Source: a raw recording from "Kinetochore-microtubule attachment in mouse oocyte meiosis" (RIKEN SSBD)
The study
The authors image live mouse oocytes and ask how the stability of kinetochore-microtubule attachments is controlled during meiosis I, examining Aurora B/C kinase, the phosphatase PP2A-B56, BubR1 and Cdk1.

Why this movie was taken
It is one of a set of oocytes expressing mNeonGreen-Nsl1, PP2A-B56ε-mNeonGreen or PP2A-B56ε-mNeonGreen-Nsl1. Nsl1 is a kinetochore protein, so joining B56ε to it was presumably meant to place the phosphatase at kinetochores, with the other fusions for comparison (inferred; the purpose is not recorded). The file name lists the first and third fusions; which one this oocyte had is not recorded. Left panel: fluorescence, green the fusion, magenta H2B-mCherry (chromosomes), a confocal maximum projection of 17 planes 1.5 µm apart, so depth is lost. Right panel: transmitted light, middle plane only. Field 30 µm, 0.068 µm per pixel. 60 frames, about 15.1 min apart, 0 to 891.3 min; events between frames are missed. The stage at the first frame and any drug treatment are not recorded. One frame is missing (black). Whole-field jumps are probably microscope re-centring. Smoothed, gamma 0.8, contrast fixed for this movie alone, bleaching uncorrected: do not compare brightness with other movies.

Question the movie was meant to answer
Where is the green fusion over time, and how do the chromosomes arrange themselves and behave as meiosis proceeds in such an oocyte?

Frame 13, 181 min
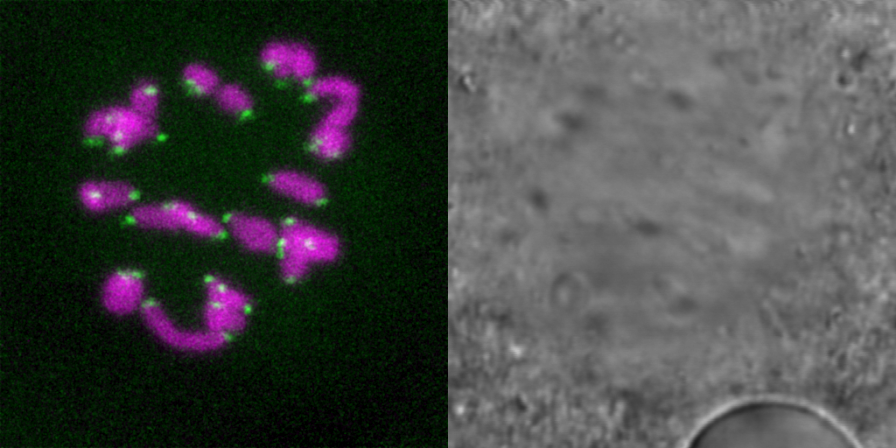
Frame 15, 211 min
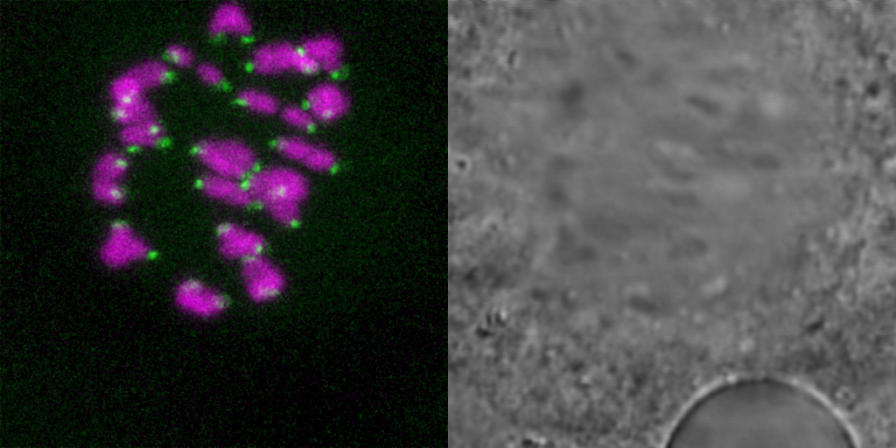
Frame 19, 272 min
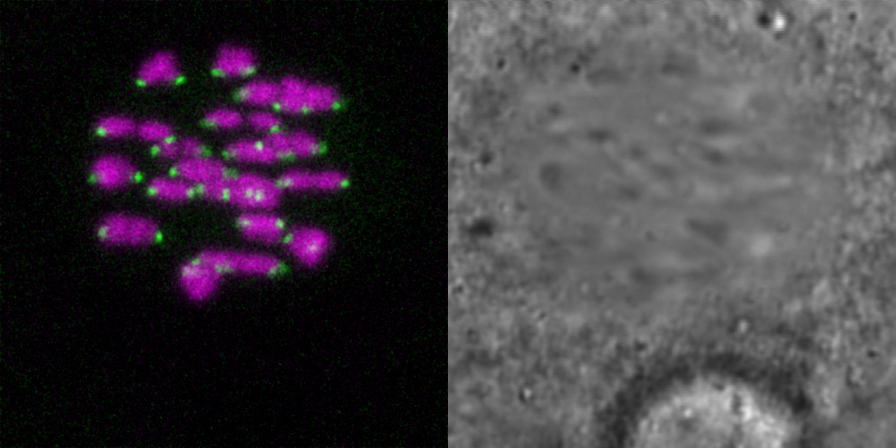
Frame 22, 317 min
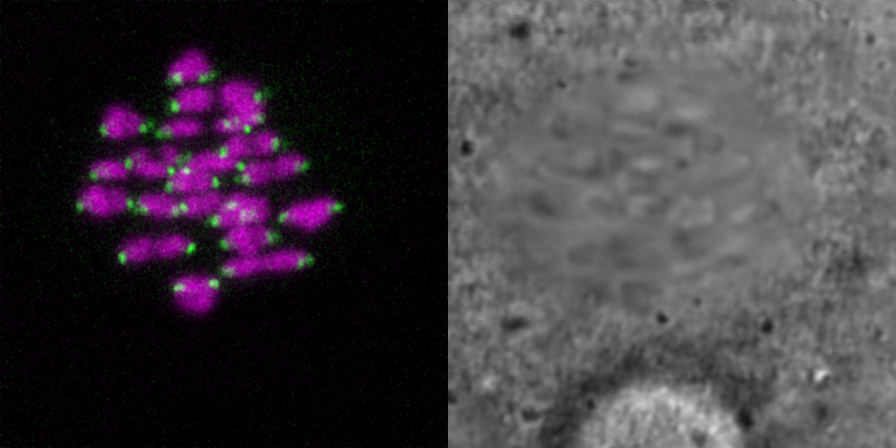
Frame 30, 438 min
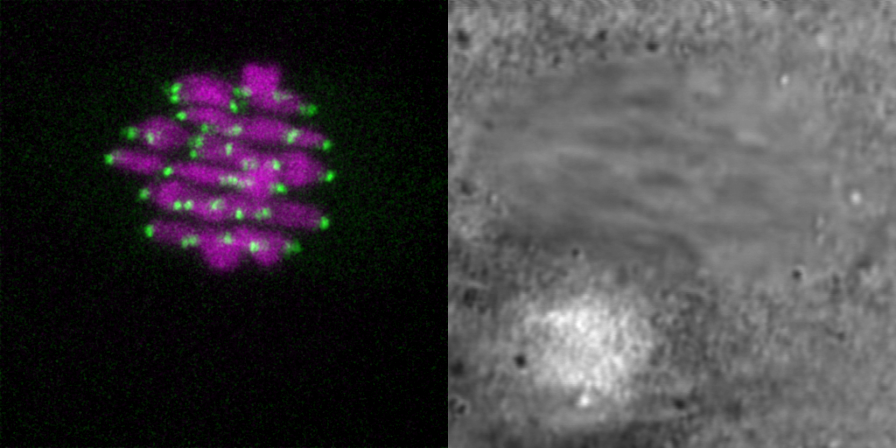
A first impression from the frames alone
Bioriented bivalents sit end to end in two offset tiers instead of sharing one equator. Seen: from about 272 to 453 min many rows hold two bivalents end to end, with fusion foci at the outer left, at the outer right and again meeting near the middle. The group stays about 15-18 µm long along the axis although most bivalents carry foci at opposite ends. Known: a bioriented bivalent is normally centred by balanced poleward pulling and arm ejection, and mouse oocytes usually form a plate before anaphase I. Inference: each bivalent has stable opposing attachments while the centring force is weak or the attachments too stable to adjust. The meeting foci raise the further possibility that neighbouring kinetochores share or are coupled through overlapping microtubules near the equator, so that one bivalent blocks its partner from centring. Projection of a hollow barrel could bring rows from different depths together.

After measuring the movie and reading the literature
Chromosome pairs spread along spindle near division
In one mouse egg cell most chromosome pairs were stretched along the spindle yet stayed spread out, two to four to a row, until the last usable picture before division; distinct layers were not detected, and one missing picture means that late gathering into a plate cannot be ruled out.

Some tests that this claim needs could not be run. Depth is lost in the maximum projection, each oocyte's fusion is unrecorded, the spindle is unlabelled, and the frame after 453 min is black. Cause is therefore untested.

Mouse oocytes normally stretch their 20 bivalents between the spindle poles and gather them at the equator before anaphase. The first reader saw stretched bivalents stacked end to end in two offset tiers.

The spread is there, in this one oocyte. In the last frame before anaphase the H2B SD along the axis is 3.29 µm; L6, which forms a plate, gives 1.8-2.75 µm. Choosing the most favourable axis does not remove the difference. Projection cannot make it either, since the axis lies in the image plane. In frame 31, 8 of 18 chromatin blobs lie over 3 µm from the median, against 1 of 15 in L6 frame 53, although L6 still had 5 of 19-20 shortly before.

The tiers are not supported. Two components were preferred in 0 of 14 frames, and profiles have one hump. The test would often miss tiers closer than 4 µm, and frames 29-31 do contain many two-bivalent rows, so this is failure to detect, not disproof. Nor is the length constant: it falls from 16.9 to 12.4 µm by frame 29, then rises to 13.7.

Close foci within rows are in excess, but about half or more look like split sister kinetochores, and about two per frame look like abutting bivalents. That is more than in L8 or L6 (0.6 and 0.4), which goes against dismissing contacts entirely; crowding could explain it.

Repetition is weak. L8 shows a similar spread, then compacts to 2.45 µm just before anaphase. L23 divides from an open arrangement with an unclear axis. So the spread state recurs clearly in 1 of 3 movies, and its persistence to the last recorded frame before anaphase in 0 of 3. A late closure in the missing frame is possible here too.

My best reading is slow or incomplete centring within ordinary variation (about 50%). A spindle defect (25%) or attachments over-stabilised by tethered B56 (20%) are not excluded; the stalled narrowing after frame 29 suits them. The nearest opened paper, PMC5797964, shows mouse oocytes with HSET excess entering anaphase with unaligned chromosomes. What is left as new is the breadth of the spread in one oocyte. The source paper could not be read beyond its abstract, and Figure S5E may already cover it. The decisive check is bivalent centres in the 17-plane stacks, across oocytes of known fusion.

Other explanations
Shares sum to 100% with the main explanation. (1) Spindle-shape or bipolarization defect, about 25%. For: known perturbations leave mouse oocyte chromosomes misaligned. Against: none measured; the spindle is unlabelled and its outline was too vague to measure. (2) Over-stable attachments from tethered B56, about 20%. For: the construct is in the set, and the abstract says that PP2A-B56 stabilises attachments; centring stalls. Against: fusion unrecorded; the group narrowed for three hours. (3) Neighbouring kinetochores coupled or blocking each other, about 5%. For: about 2 gapped contacts per frame against 0.4-0.6 in the other two movies. Against: most close foci are sister-like or ambiguous; the higher density and focus count here (about 57 against 40 in L6) would raise contacts by chance; no random-placement control was run. Projection is not an alternative for the spread, but it can make end-to-end rows and close foci.

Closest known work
Nearest opened: PMC5797964 (passages). HSET overexpression in mouse oocytes: 40% have chromosomes unaligned before anaphase and still divide, controls never. Same: meiosis I chromosomes off the plate before anaphase. Different: defined motor perturbation, some chromosomes outside a main plate. Left as new: only the broad spread of most stretched bivalents, in one oocyte of unknown fusion. PMC12214816 (passages): MPS1 inhibition gives late bipolarization and misalignment, measured by 3D kymographs along the spindle axis; the analysis needed here. PMC7253481 (passages): Prc1 depletion delays bipolarization and increases misalignment, with delayed anaphase. PMC12457643 (passages): prometaphase belt, stretching, then alignment; misalignment when Kif11 is reduced. PMC7363986 (passages): summarises the source paper's attachment findings. PMC7787666 (abstract only): PP2A-B56 in worm oocyte congression; other species, loss of function.

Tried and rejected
Two tiers: 0 of 18 frame tests (14 by blob centres, 4 by paired foci on the same frames) favoured two components; limited power below 4 µm. Close foci as proof of coupled neighbours: excess found, then mostly sister-like or ambiguous; no random-placement control. Wrong axis as the cause of the spread: rejected by minimising over angle. Automatic focus pairing: visible errors, used as support only. Spindle shape from transmitted light: too vague. Persistence of end-to-end partners: not tracked. Could not be run: 3D positions, fusion identity, attachment stability, source figures.

